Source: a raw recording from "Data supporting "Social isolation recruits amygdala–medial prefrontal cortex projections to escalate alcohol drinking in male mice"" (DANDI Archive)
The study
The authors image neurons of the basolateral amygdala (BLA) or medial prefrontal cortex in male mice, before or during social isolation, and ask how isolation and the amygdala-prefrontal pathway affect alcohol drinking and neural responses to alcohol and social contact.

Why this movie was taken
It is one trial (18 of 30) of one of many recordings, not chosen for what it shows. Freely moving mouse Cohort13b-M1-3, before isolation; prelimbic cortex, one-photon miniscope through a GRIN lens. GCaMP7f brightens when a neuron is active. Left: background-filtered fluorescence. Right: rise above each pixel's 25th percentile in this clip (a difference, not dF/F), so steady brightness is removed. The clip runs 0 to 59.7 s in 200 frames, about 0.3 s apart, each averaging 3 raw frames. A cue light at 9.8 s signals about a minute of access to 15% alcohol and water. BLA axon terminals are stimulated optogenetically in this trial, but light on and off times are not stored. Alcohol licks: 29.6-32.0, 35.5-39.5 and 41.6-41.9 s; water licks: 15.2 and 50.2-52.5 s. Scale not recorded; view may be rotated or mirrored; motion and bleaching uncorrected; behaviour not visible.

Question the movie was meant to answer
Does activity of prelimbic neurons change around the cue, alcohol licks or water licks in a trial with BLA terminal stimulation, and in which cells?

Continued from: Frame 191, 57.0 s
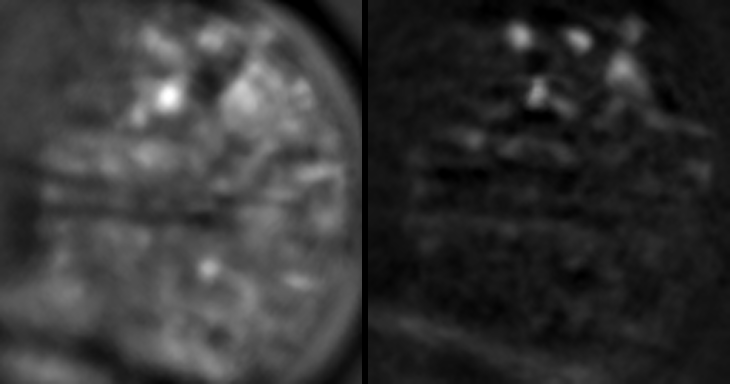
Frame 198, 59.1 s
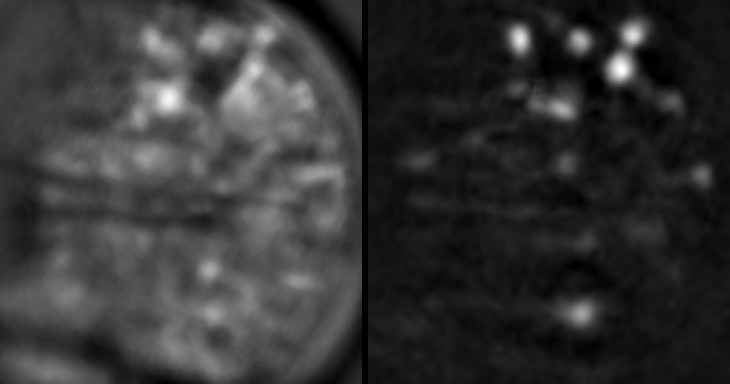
About four to seven seconds after the last water lick, prelimbic cortex recruits another group of cells, with no licking to drive them directly. Seven sites begin to rise within about a second, from 56.7 to 57.6 s. Two adjoining sources near the margin strengthen by 57.6 s and stay bright in both views, and the compact cell beyond the cluster climbs to a peak near 58.2 s, so all three have probably begun repeated firing. Beyond the isolated compact cell, a broad source emerges by 57.3 s and climbs to 59.1 s; it lies beside, not on, the broad cell of the cue period, so it is probably a different neuron.

The lens-edge cell that flashed at 19 s and 34 s peaks again near 57.6 s and fades. A small source by the vessels, at the place of the central patch's compact spot, appears clearly at 58.2 s and soon dims. The pair's partner keeps fading while the source adjoining it strengthens, supporting separate neurons.

Shared BLA input, movement or a post-drinking state is possible, but this many onsets could coincide by chance, recruitment remains sparse, and one trial without light times cannot identify the cause.

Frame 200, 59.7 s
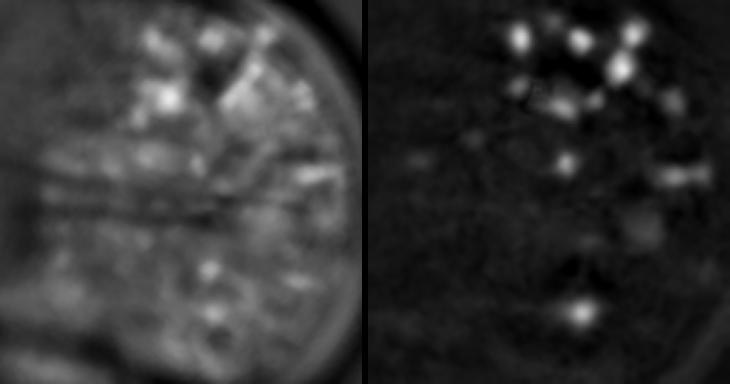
As the clip ends, about seven seconds after the last water lick, prelimbic cortex is still recruiting individual cells while the already active group mostly holds its calcium. A small cell beside the vessels, at the central patch's compact spot, brightens again at each step from 59.1 to 59.7 s in both views, so it is probably firing once more. Between the cluster and the margin sources, the compact cell of the first alcohol bout brightens at 59.4 and 59.7 s, without any alcohol lick. The pair's first cell, quiet since about 30 s, has also been climbing since 58.2 s, on the other side of its partner. Tissue movement is too small to explain these rises.

Beside the lens edge, the inner part of the elongated source jumps only at 59.7 s. Movement does not account for it, but one frame cannot show that firing lasts. The broad source beyond the isolated cell stays high, and the pair's partner weakens slightly.

Across this trial, sparse cells turned over around the cue and both drinks, without a clear shared response. Without light times or other trials, BLA effects cannot be separated from ongoing activity.

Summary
Prelimbic pyramidal cells and interneurons form a local circuit that receives BLA excitation and BLA-driven feedforward inhibition in slice work (PMC4804386). Spiking admits calcium, which brightens GCaMP7f. Here, activity stayed sparse and kept passing between cells. Before the cue, one of a neighbouring pair held high calcium from about 2.7 s. The top cell began climbing by 8.7 s, before the cue; a broad cell climbed steeply from 9.6-9.9 s, and several dimmer cells joined by 12.6 s. A margin cell fired from 12.9 s. Several cells rose around the water lick at 15.2 s, some beforehand. The top cell peaked again near 18.3 and 27.6 s. The compact cell below it jumped by 29.7 s, stayed bright to 33.3 s, then faded through the second alcohol bout. Five cells switched on at 33.9-35.1 s, before that bout. The pair's partner was low near 8, 33 and 42-46 s and bright again by 50 s. From 56.7 s another group rose. Tissue moved by only about half a pixel of the original recording, too little to explain most of these changes.

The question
Partly. Cells change around every event, but in different, staggered subsets, and often before the event. No event window, including the three seconds after the cue and each lick bout, held more onsets than randomly shifted times would give. The compact cell's jump (29.1-29.7 s) brackets the first alcohol lick, but it was not repeated in the second bout and the cell brightened again at 59.4 s without alcohol. The pair's partner is bright near both water periods, but also at other times, and its lows do not follow bout ends: they start before the first alcohol bout, during the second, and once with no drinking. In other work, licking activates many medial prefrontal neurons in rats (PMC3622888); this trial neither shows nor excludes that. Hidden behaviour, missing light times and a single trial prevent attribution to cue, drink or BLA input.

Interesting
1. The small cell between the compact and vessel-side cells jumps at 35.1 s and 49.5 s, each time less than a second before a bout (alcohol at 35.5 s, water at 50.2 s). It may signal approach to a spout, whichever the drink. Unsure: it also rose weakly near 5 s and not before the other licks. Test: align this cell to all bout starts across the 30 trials, with video-scored approach, with and without light.

2. The same places light up repeatedly: the lens-edge cell at 19.5, 34.2 and 57.6 s, and the top cell around the cue and at 27.6, 51.9 and 55.5 s. Cells may be drawn from a recurring pool, perhaps tied to behavioural state. Fairly sure these are the same neurons. The source in the upper tissue at 0.0 s only partly overlaps the one at 58 s and may be a neighbour. Test: track cells across all trials and compare their reuse with shuffled data and scored behaviour.

3. After a peak, cells here lose half their rise in roughly 2-7 s, against about 0.3 s reported for this indicator in another preparation (PMC10060165). Seconds-long fading also appears in recordings without stimulation, so BLA light is not needed. Strong bursts, calcium buffering or continued firing could slow the fall. Sure of the slowness, unsure of the cause. Test: record spikes alongside GCaMP7f, then block NMDA receptors locally.

